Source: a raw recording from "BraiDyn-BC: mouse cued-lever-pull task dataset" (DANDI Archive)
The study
Water-restricted, head-fixed mice learn over 15 sessions to pull a lever with the right forelimb within 1 s of a tone and hold it for water, while calcium activity is imaged across the dorsal cortex. The collection was made to relate cortex-wide activity to movement and learning.

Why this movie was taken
One recording of many, not chosen for its content; training day 1, male VGluT1-Cre::Ai162 mouse, 197 days old. GCaMP6s in excitatory neurons, seen through intact skull, reports population activity, not single cells. Olfactory bulbs top, visual cortex bottom, left hemisphere left. Left panel: blue-excited fluorescence. Right panel: blue minus violet dF/F, brighter = more active, relative to each pixel's 25th percentile in the clip, -5.6% (black) to +30.5% (white); some blood-flow signal may remain on vessels. 199 frames, 0-59.4 s, about 0.3 s each (9 raw frames averaged), so fast events blur. No spatial scale. Tones with successful pull: 3.9, 16.6, 41.1 s (water 4.3, 16.8, 41.4 s); missed tones: 33.9, 49.3, 59.2 s. Main lever pulls: 4.3-5.0, 7.0-7.4, 9.8-11.7, 12.4-12.9, 16.8-18.3, 20.9-21.5, 25.4-26.3, 29.5-30.2, 36.4-37.2, 41.4-43.1, 51.8-52.6 s, most with licking. Body movement was highest in 10-12 and 42-44 s.

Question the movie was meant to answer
How, if at all, does activity across the dorsal cortex change around tones, lever pulls, licking and water, and where?

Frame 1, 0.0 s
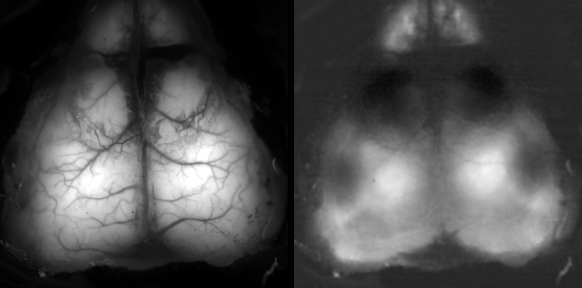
The excitatory neurons of both cerebral hemispheres are being watched through the intact skull, from the olfactory bulbs in front, through frontal motor and central somatosensory cortex, to visual cortex at the back. When these neurons fire, calcium enters and GCaMP6s brightens. Each pixel pools many cell bodies, dendrites and axons, and the indicator's slow decay makes activity outlast the spikes. Motor, sensory and visual areas are linked through the thalamus, corticocortical axons and the callosum, so they often rise and fall together across the midline. The experiment asks how a tone, a right-forelimb pull, licking and water engage this network on the first training day, when the tone probably means little to the mouse.

No tone has sounded, but the cortex is not at rest. Activity is high in paired central patches, probably limb and trunk somatosensory cortex (about 26% dF/F), and moderately high in posterior, largely visual cortex and the olfactory bulbs, while frontal motor cortex sits near its low level. A brief lever movement is recorded at 0.1 s, inside this averaged frame, but GCaMP6s rises too slowly for it to explain so strong a signal, so the mouse was probably already moving or aroused before the clip began. The near mirror symmetry fits whole-body movement or a shared bilateral state. One frame cannot separate these, or show whether the activity is rising or fading.

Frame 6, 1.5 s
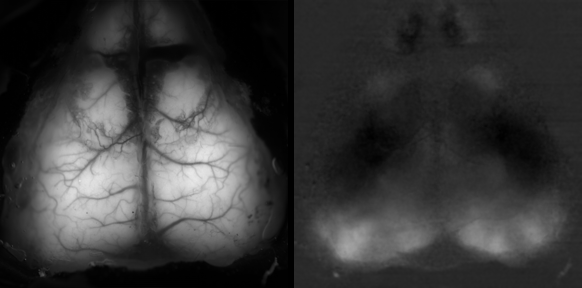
The bilateral activity present at the start is ending before any tone, so it was a passing event already under way, and the brief lever movement at 0.1 s does not prolong it. The paired central patches, probably limb and trunk somatosensory cortex, fade first, losing about half their excess within 0.6 s and most of it by 0.9 s. Posterior, largely visual cortex holds on, brightens briefly in its outer parts near 0.6 s, and only then declines, remaining the most active region. The olfactory bulbs brighten slightly at 0.3 s and then fall steeply until about 1.2 s. Excitatory firing has probably fallen sharply, with calcium clearance and slow GCaMP6s unbinding shaping the fade, but these differences in timing suggest that regional inputs did not stop together.

Frontal cortex moves the other way, recovering from its low after 0.6 s to leave weak paired anterolateral foci, while the lowest signal shifts back into lateral sensorimotor cortex. The mirrored sequence fits a bilateral change of state or the end of a movement. Residual blood-flow signal could deepen the lows.

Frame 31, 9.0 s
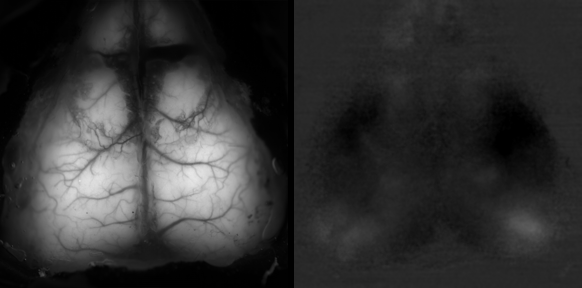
The excitatory network responds broadly around two pulls, and the similarity of the responses points to movement more than to tone or reward. Before the tone, frontal motor cortex switches on abruptly on both sides at 2.4 s, with lateral bands that are probably whisker or face cortex, then fades to about 4% by tone time while most other cortex is low. Body movement is low then, so that wave was probably spontaneous or tied to small face or whisker movements.

After the tone, first pull, licking and water, activity at 5.4 s is strong in the paired central patches, posterior cortex and olfactory bulbs, while frontal cortex is weak. The cortex has largely quieted by 6.6 s, but the bulbs stay active, perhaps through sniffing. The pull at 7.0 s has no tone, water or lick contact, yet the order repeats: frontal and lateral cortex rise in the frame that includes pull onset, and a weaker central and posterior response peaks at 7.5 s. It fades through a deep frontal low near 8.4 s, leaving at 9.0 s a small posterior focus, stronger on the right.

A right-forelimb command alone should favour left cortex; this symmetry suggests bilateral posture or arousal. The resemblance to the opening pattern strengthens the guess that it followed movement.

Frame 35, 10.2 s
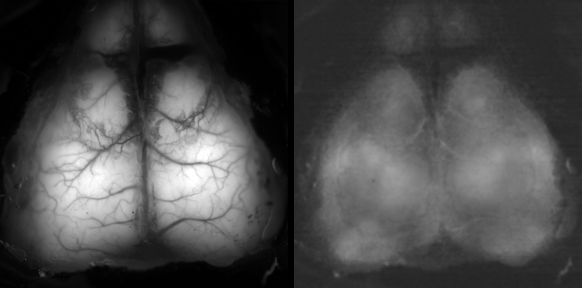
The cortex builds a self-initiated, uncued action: frontal neurons rise first and somatosensory cortex follows, with no tone or water to drive them. At 9.3 s, before the listed pull at 9.8 s, small paired frontal foci and weak central patches appear while lateral cortex is still low. Frontal motor cortex strengthens on both sides at 9.6 s, though that averaged frame may include pull onset. By 9.9 s it is strong, and lateral cortex, probably whisker or face somatosensory, has switched from lowest to among the most active, more so on the right. At 10.2 s frontal activity eases as the central limb and trunk patches take over, with posterior cortex and the bulbs also up.

This order fits motor preparation followed by sensory feedback from moving limbs, trunk and face, with arousal probably adding a global rise. The mirrored pattern, as body movement nears its peak, again argues for whole-body action rather than a right-forelimb command alone. Bright vessel lines suggest some blood-flow or brain-motion contamination.

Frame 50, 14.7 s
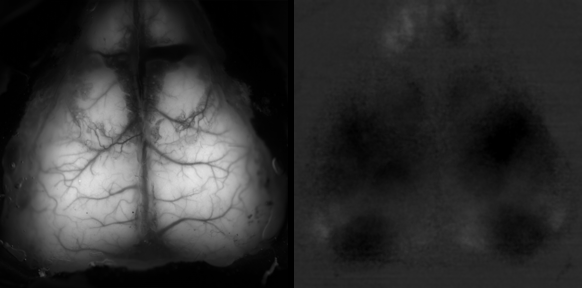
Somatosensory and posterior cortex sustain the response through the long pull while frontal cortex drops out, as expected if sensory feedback and arousal outlast the movement command. By 10.8 s the central limb and trunk patches are strong and anterolateral frontal cortex is low. At 11.7 s, as the pull ends, activity has spread forward and outward, more on the right, but a lateral pocket on each side, possibly whisker cortex, stays lower than its surroundings, so the rise is not uniform.

The network is already weakening when the next pull starts at 12.4 s, and frontal cortex is near baseline before and during it, so a visible frontal rise is not needed for every pull. Limb-trunk and posterior cortex then partly recover from 12.9 s, perhaps from that pull's feedback; no lick contact accompanies it. By 13.8 s the central patches have collapsed, leaving outer posterior bands and weak paired foci near the frontal midline. The olfactory bulbs dip and rebound too, but stay strong at 13.8 s, which fits separate drive such as sniffing.

By 14.7 s nearly all cortex is quiet, with visual and lateral sensorimotor areas lowest. Reduced firing probably dominates, though delayed blood-volume changes could deepen this undershoot.

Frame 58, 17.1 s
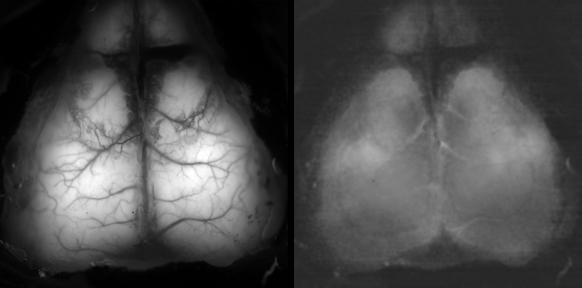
Frontal excitatory neurons become active well before the tone, so the mouse may already be preparing to move when it sounds. At 15.0 s frontal motor cortex rises on both sides with the posterior midline, probably retrosplenial cortex. The midline rise fades by 15.6 s, whereas frontal activity strengthens by 15.9 s and spreads into anterolateral sensorimotor cortex. Limb-trunk and visual areas lag, so this is not a uniform arousal rise.

Around the 16.6 s tone, frontal activity shows no clear added step and is slightly weaker by 16.8 s. A small tone response could be hidden by averaging and slow GCaMP6s. The pull, only 0.2 s after the tone, may therefore have been partly a lucky self-initiated action.

By 17.1 s activity peaks in paired lateral patches, probably forelimb or face somatosensory cortex, while posterior cortex and bulbs rise abruptly. Limb feedback, licking and water coincide here and cannot be separated; bright vessels suggest some motion or blood-flow contamination.

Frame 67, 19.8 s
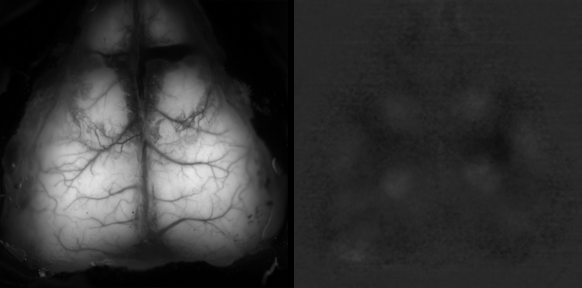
The response moves from the lateral sensorimotor patches into the central patches, probably hindlimb and trunk somatosensory cortex, as if the pull recruits the whole body. The central patches brighten by 17.4 s, more on the right, and are strong on both sides at 18.0 s, while frontal cortex has already dropped. An uncued, unrewarded pull gave a similar frontal-to-somatosensory order, so water is not needed for it.

After the pull and the recorded licking both end at 18.3 s, activity contracts into arcs around a low lateral pocket, probably whisker cortex. The arcs' anterolateral ends, possibly mouth or forelimb cortex, persist to 19.2 s, so they need another source, perhaps swallowing, jaw movement or repositioning of the forelimbs, helped by slow GCaMP6s decay. Lateral visual cortex falls lowest at 19.2 s, then recovers slightly.

The bulbs become patchily active by 18.0 s, perhaps from groups of odour-driven glomeruli or sniffing, but fade by 19.2 s, before the central patches. They therefore do not always outlast cortex. By 19.8 s only faint frontal and central foci remain; slow GCaMP6s decay probably stretched this fade.

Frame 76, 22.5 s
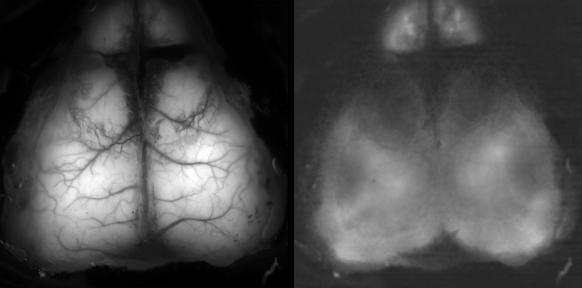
The cortex repeats its frontal-to-somatosensory sequence around another uncued, unrewarded pull, which strengthens the link to self-initiated movement. The posterior midline, probably retrosplenial cortex, brightens first at 20.1 s, while frontal cortex is still at baseline and lateral sensorimotor cortex is falling. By 20.4 s lateral sensorimotor and visual areas are deeply low, and the midline has faded to slightly above baseline. Frontal neurons rise on both sides at 20.7 s, with a small right lateral focus, in a frame that also includes pull onset at 20.9 s, so a lead over the pull is not shown, though frontal cortex does precede limb-trunk cortex. During the pull, activity spreads through lateral cortex at 21.0 s, when bright vessels suggest some motion or blood-flow contamination.

By 21.6 s frontal activity has dropped and the central limb-trunk patches, visual cortex and patchy bulbs are strong. The cortex eases slightly by 21.9-22.2 s, then brightens again at 22.5 s, especially in outer posterior cortex. Slow GCaMP6s decay alone cannot produce that second rise. A second, very short lever pull is recorded at 22.1 s with no lick contact, and body movement is high, so renewed limb or body movement is the likely source. The lateral pocket, possibly whisker cortex, stays comparatively low.

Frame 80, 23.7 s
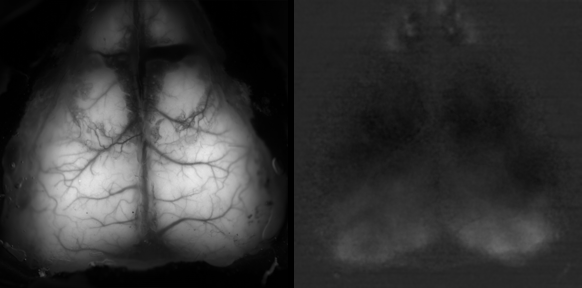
The second wave of cortical activity, which followed a very short lever pull at 22.1 s, peaks and then collapses with no tone, water or lick contact. Body movement averages twice the session level over 22-24 s, so feedback from a posture or limb movement probably drove it, and its decline suggests that this input stopped. At 22.8 s outer posterior cortex, largely visual, brightens further along with a focus at the front of the right central patch, probably limb somatosensory cortex, while the core of both central patches and the left front are already dimming. The two sides therefore do not follow identical courses.

Most of the loss comes between 22.8 and 23.4 s, when limb-trunk signal falls from about 14% to 2%, probably a sharp drop in excitatory firing that slow GCaMP6s makes look more gradual. The low deepens in medial frontal cortex at 23.4 s, then extends back into lateral sensorimotor cortex by 23.7 s. Posterior visual cortex outlasts the rest, more on the right, and the bulbs fall to patchy remnants. This shutdown order resembles the opening one, suggesting a recurring way of returning to quiet, though delayed blood-volume changes could deepen the lows.

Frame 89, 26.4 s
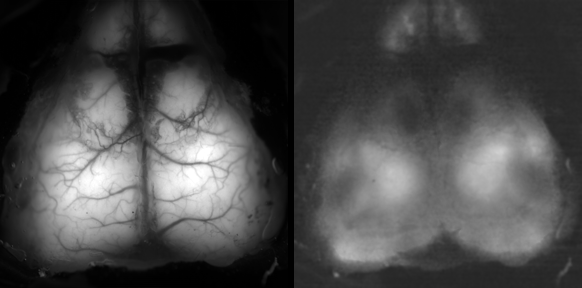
Frontal excitatory neurons ramp up over more than a second before another uncued pull, the clearest lead so far and too long to blame on averaging. At 24.0 s, while the lateral sensorimotor low deepens and posterior visual activity lingers, paired anterolateral frontal foci appear, perhaps licking-related motor cortex. By 24.6 s the activity covers more medial frontal motor cortex and visual cortex has faded. By 25.2 s, just before the pull at 25.4 s, it extends back into lateral sensorimotor cortex on both sides. This fits motor preparation, though small unlisted movements could also drive it.

Once the pull begins, central limb-trunk and outer posterior cortex rise steeply by 25.8 s and strengthen by 26.4 s, while medial frontal activity drops, consistent with sensory feedback plus arousal. The bulbs, low during the frontal ramp, recover only with the pull, perhaps through sniffing, so they do not share the preparatory drive.

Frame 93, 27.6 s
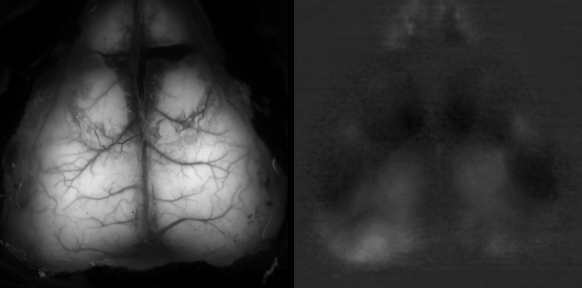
The cortex shuts down about half a second after the uncued pull ends. This time there is no second wave: one second after the pull, activity is falling steeply. No second lever movement is recorded, whereas the rebound after the previous uncued pull followed one, so a rebound probably needs renewed movement and is not an automatic consequence of pulling.

The central limb-trunk patches hold until 26.7 s, then lose most of their excess by 27.6 s. Medial frontal cortex and the lateral pockets, possibly whisker cortex, sink lowest. Small anterolateral foci, possibly mouth or forelimb cortex and slightly stronger on the right, stand out at 27.0-27.3 s before fading, although lick contacts ended at 26.2 s; they may be brief residual mouth or limb feedback. The bulbs fade mainly after 27.0 s.

Left visual cortex keeps a compact focus at 27.6 s while its surroundings quiet, so local input probably continues there. Earlier remnants favoured the right, so posterior visual cortex outlasts the rest repeatedly, but without a fixed side. Blood-volume changes could deepen the lows.

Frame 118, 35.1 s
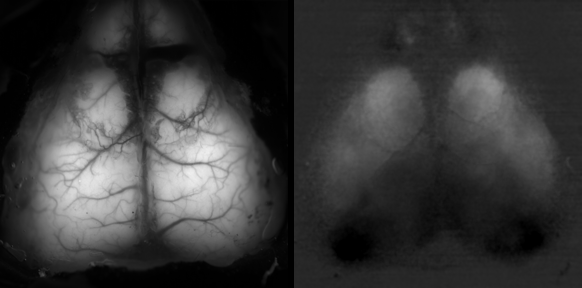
Frontal motor cortex becomes strongly active around the missed tone without a listed pull, so frontal activity alone does not guarantee the action. From a deep cortex-wide low at 28.5 s, frontal motor cortex rises on both sides at 29.1-29.4 s, before and into the onset of the uncued pull at 29.5 s; the familiar limb-trunk and outer visual areas follow by 30.0 s. By 31.2 s the cortex has mostly quieted while the bulbs stay bright, perhaps through sniffing.

Limb-trunk cortex then sinks deeply from 31.8 to 33 s. Body movement stays at 0.4 of the session mean from 32 to 36 s, so the mouse is probably still, though blood volume may contribute. Frontal foci flare at 32.4 s, nearly vanish at 32.7 s and return by 33.0 s. Separate lateral patches, probably whisker cortex, and visual foci join by 33.6 s. All this precedes the tone at 33.9 s, so the tone did not start it.

After the tone, visual cortex falls to its lowest level while frontal signal climbs from about 5% to 10% by 35.1 s, just after the 1 s response window, and runs into lateral sensorimotor cortex. This resembles the ramp before the 25.4 s pull and may be preparation, but a late tone response or small movements could add to it.

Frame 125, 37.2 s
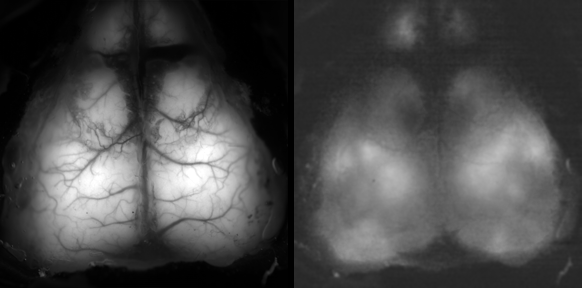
Frontal neurons hold their activity on both sides until the uncued, unrewarded pull at 36.4 s, which makes preparation a better reading of the rise around the missed tone, although a late tone response is not excluded. Before the pull the network splits: frontal motor cortex and the lateral patches, probably whisker cortex, stay active, while the central limb-trunk patches sink to a deep low by 36.0 s. Body movement is low until then, so that selective drop probably reflects still limbs, perhaps with local inhibition or some blood-volume contribution, while the whiskers may move. Visual cortex has already recovered from its low by 36.0 s, so its input changes before limb-trunk cortex responds, perhaps through arousal.

By 36.6 s the pull has brought up nearly all cortex and the bulbs. Frontal activity then eases, most clearly near the midline, as limb-trunk and more anterolateral somatosensory cortex, perhaps forelimb or mouth, strengthen through 37.2 s, consistent with sensory feedback. Whisker cortex dips before the pull and then climbs by about 7% dF/F, against more than 20% in limb-trunk cortex, so it joins the wave only weakly and some of that rise may be light scattered from its neighbours. The left bulb is stronger than the right.

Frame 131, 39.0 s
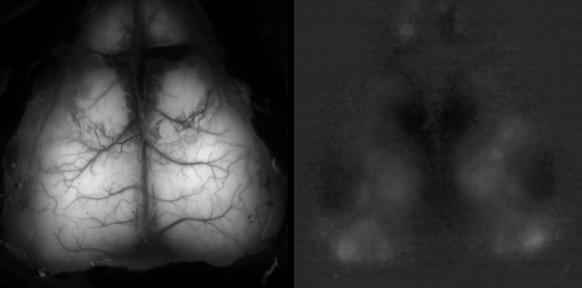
Somatosensory cortex outlasts the pull by nearly a second, so ongoing input must be sustaining it; GCaMP6s decay alone would not make the right limb-trunk patch brighten until 38.1 s. Lick contacts end at 37.5 s, so the later part is better explained by posture or limb repositioning. The left focus at the front of its patch, perhaps cortex for the pulling right forelimb, peaks by 37.5 s and then fades, while its right counterpart stays strong to 38.1 s. That could reflect a later left-limb adjustment, but this is a guess.

Shutdown again starts in front. Frontal motor cortex loses its activity from 37.5 s, falls just below baseline by 38.4 s and reaches a deep medial low at 38.7-39.0 s, as the lateral pockets, possibly whisker cortex, also sink. The central patches collapse only after 38.1 s. The bulbs strengthen until about 38 s, the right partly catching up, then fade, perhaps with sniffing.

By 39.0 s weak central patches and outer posterior, probably visual, foci remain on both sides, against lows that blood-volume changes could deepen.

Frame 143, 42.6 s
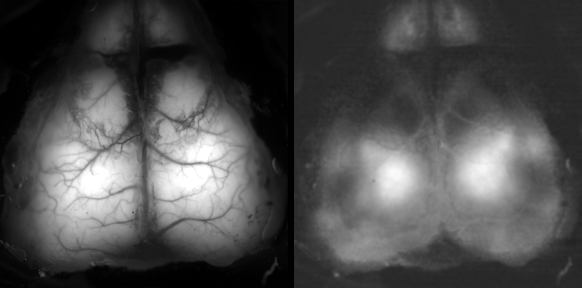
The cortex makes its most intense limb-trunk response so far during this rewarded pull, though only slightly above the earlier best, and the frontal activity before it is not held until the pull, unlike before the 36.4 s pull. Compact outer visual foci, stronger on the right, stand out at 39.6-39.9 s with little else active. Weak frontal foci at 39.6 s nearly fade by 40.2 s, then return strongly on both sides by 40.8 s with the lateral patches, probably whisker cortex. This precedes the 41.1 s tone, so the tone did not start it. By 41.4 s, at pull onset and water, both have largely faded, with no obvious added tone response. Body movement was low, so the wave may have been a whisker or face movement, or preparation released early; a frontal rise predicts pull timing only loosely.

Limb-trunk, visual cortex and bulbs rise from 41.7 s. The central patches then intensify by 42.6 s while frontal cortex stays weak, fitting feedback from the long pull and strong body movement; water and licking may add. The former lateral patches now look like pockets. They remain about 5% above baseline, so they are less driven than limb-trunk cortex rather than silenced, which is compatible with separate whisker drive. Bright vessels suggest some motion or blood-flow contamination.

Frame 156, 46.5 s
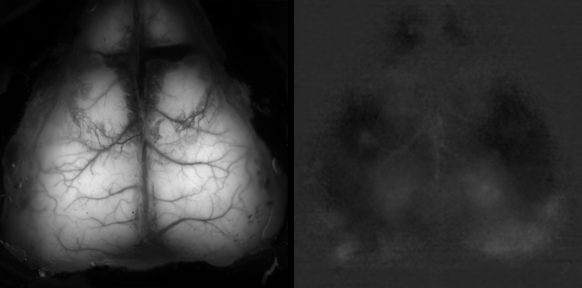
Limb-trunk cortex stays at its plateau well past the long pull while the mouse keeps moving. The main pull ends at 43.1 s, but further short pulls are recorded at 43.4-43.8 and 44.3 s and body movement is at its highest, so lever and whole-body movement cannot be separated as the source of this new input. The left core is at the top of the measured range, so any further strengthening would not show. The patches ease by 44.4 s, while outer visual cortex remains strong, perhaps through arousal or movement signals. Licking ended at 42.9 s, so it does not sustain the later part.

The large collapse falls between 44.4 and 45.3 s, after the last of those pulls. Frontal motor cortex and the lateral pockets, possibly whisker cortex, sink deepest, and the bulbs lose nearly all their excess, perhaps as sniffing subsides. At 45.9 s limb-trunk and especially outer visual cortex rebound modestly, just after another brief pull at 45.5-45.7 s, which gives a likely source for the renewed input.

By 46.5 s frontal cortex has recovered from its low as lateral sensorimotor cortex sinks, repeating the opening order. Only faint right-biased central and posterior foci and a small left visual one remain. Delayed blood-volume changes could exaggerate these moving lows.

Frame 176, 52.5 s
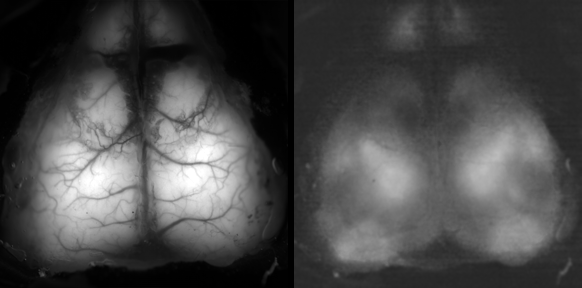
Frontal cortex is again active before and well after a missed tone, and the mouse pulls 2.5 s late, as after the 33.9 s tone. Frontal motor cortex switches on abruptly on both sides at 47.1 s together with lateral patches, probably whisker cortex and stronger on the right, while body movement is low. Frontal activity then persists, and a left-biased focus at 48.3-49.2 s may be forelimb cortex during a small right-forelimb adjustment. Visual foci rise from 48.9 s, before the tone at 49.3 s; lateral somatosensory cortex joins in the frame that contains the tone. Frontal cortex makes no clear step there. The tone therefore did not start the visual rise, and any tone contribution is unproven.

By 50.4 s a strong frontal-to-lateral band contrasts with deeply low visual cortex. In other work sounds suppress visual cortex in darkness [PMC6544434], while much sound-evoked visual activity follows small movements the sound triggers [PMC9905016], but a similar low occurred before the uncued 25.4 s pull, so it may belong to preparation or stillness. At 51.6 s frontal activity still holds and compact visual foci have returned, while limb-trunk cortex stays low. During the pull, limb-trunk cortex, outer visual cortex and bulbs surge by 52.5 s as frontal activity drops, consistent with bilateral feedback without water.

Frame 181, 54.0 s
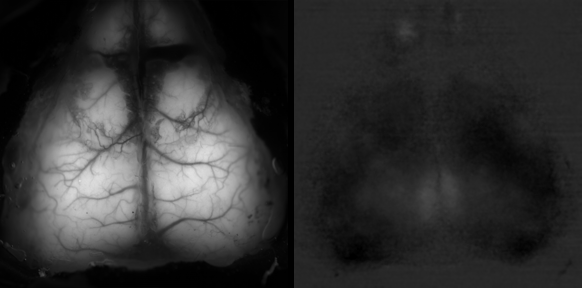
The cortex returns to quiet within about a second of the pull's end, and a midline area then becomes weakly active as the rest falls. The left limb-trunk patch peaks at 52.8 s, just after the pull, and strengthens toward its front, perhaps feedback from the right forelimb, while the right patch is already declining. Medial frontal cortex is already sinking. Visual cortex loses most of its excess by 53.4 s, before the limb-trunk patches do, so it does not always outlast the rest. Anterolateral foci, possibly mouth or forelimb cortex, linger to 53.7 s on both sides, about a second after the last lick contact, so residual jaw or limb movement is a better guess than licking. The bulbs stay strong until about 53.1 s, then fade to a left remnant.

By 54.0 s paired posterior midline foci, probably retrosplenial cortex, have brightened slightly while lateral sensorimotor and outer visual cortex reach deep lows. Decay cannot explain this rise, so retrosplenial neurons probably receive fresh input. Similar midline rises came out of quiet at 15.0 s, together with frontal activity, and at 20.1 s, before it, so they may belong to the switch between states, though blood-volume changes along the midline vessel could contribute.

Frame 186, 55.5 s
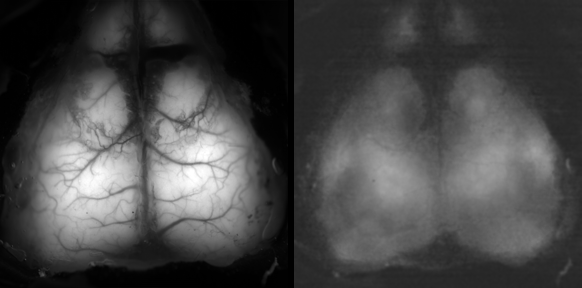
The cortex runs its frontal-to-somatosensory sequence around a short, uncued lever pull at 55.0-55.3 s, with lick contacts from 55.3 s but no tone or water, so neither is needed for it. The retrosplenial foci fade by 54.3 s, and lateral sensorimotor and visual cortex sink to a deep low at 54.6 s, with frontal cortex no higher than baseline.

The midline foci then return more strongly at 54.9 s, with weak frontal activity, in a frame that also includes pull onset. By 55.2 s paired frontal motor foci, stronger on the right, and lateral patches, probably whisker or face cortex, are active. Frontal cortex therefore rises with this pull rather than clearly before it, so the long ramps seen before some other pulls are not obligatory, although it still precedes limb-trunk cortex. At 55.5 s limb-trunk cortex, outer visual cortex and bulbs surge as the frontal foci weaken, consistent with movement followed by feedback, licking and sniffing.

As at 15.0 s, midline activity accompanies early frontal recruitment, perhaps as part of the switch out of quiet. Bright vessels at 55.2 s suggest slight contamination.

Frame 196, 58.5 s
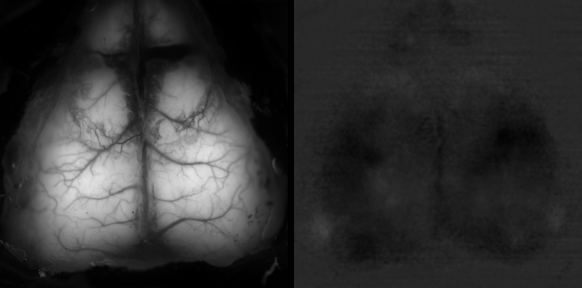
The limb-trunk cortex gives one of its strongest responses of the movie after a pull of only 0.3 s, with no tone or water, so its size does not follow the length of the lever pull. Between 55.5 and 56.1 s the central patches surge, the left as a compact core and the right more broadly, and they hold through 56.4 s as frontal activity drops. Licking stops at 55.6 s, but body movement over 56-58 s is nearly twice the session mean, so a hindlimb or trunk movement, such as a push or posture shift, probably sends most of this feedback. The response equals that of the 42-44 s bout, whose average body movement was higher, but the left core reaches the top of the measured range in both, so peak sizes cannot be compared closely.

Most of the activity is lost between 56.4 and 57.6 s. Frontal cortex sinks first, and by 57.6 s the low spreads into lateral sensorimotor cortex. Outer visual cortex and the bulbs, especially the left, persist longer, perhaps through arousal and sniffing. At 58.2 s paired posterior midline foci, probably retrosplenial cortex, brighten for one frame while limb-trunk cortex is quiet. By 58.5 s frontal cortex has recovered to near baseline but is not ramping 0.7 s before the tone. Delayed blood-volume changes could deepen the lows.

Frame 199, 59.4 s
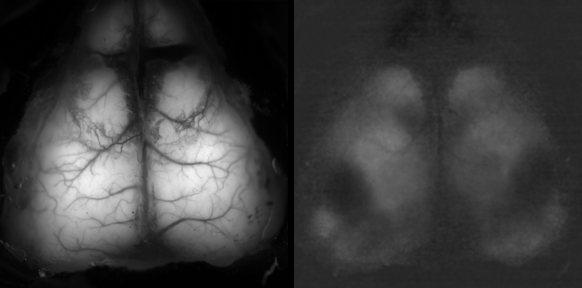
Another frontal-to-somatosensory wave starts just before the last tone, so the tone did not trigger it. By 58.8 s, 0.4 s before the tone and one step after the brief midline rise at 58.2 s, frontal motor cortex has switched on abruptly on both sides, with a band reaching into lateral sensorimotor cortex. Such frontal waves recur so often that the overlap with missed tones may be chance.

Activity moves back by 59.1 s. At 59.4 s the medial frontal part has dropped, while limb-trunk cortex, stronger on the left, and outer visual cortex are moderately active around low lateral pockets. No pull is recorded and body movement is about half the session mean, so this weaker limb-trunk response could reflect a small right-forelimb adjustment. The bulbs dip instead of joining, so their drive, perhaps sniffing, is separable.

No tone-evoked step is visible, but the movie ends too soon to exclude a later one. Over the whole minute limb-trunk signal follows body movement (correlation 0.84 in 2 s bins) whereas frontal signal does not (-0.12). Movement and its feedback therefore explain the limb-trunk waves better than tone or water; the frontal waves probably reflect preparation, face or whisker movement, or internal state.

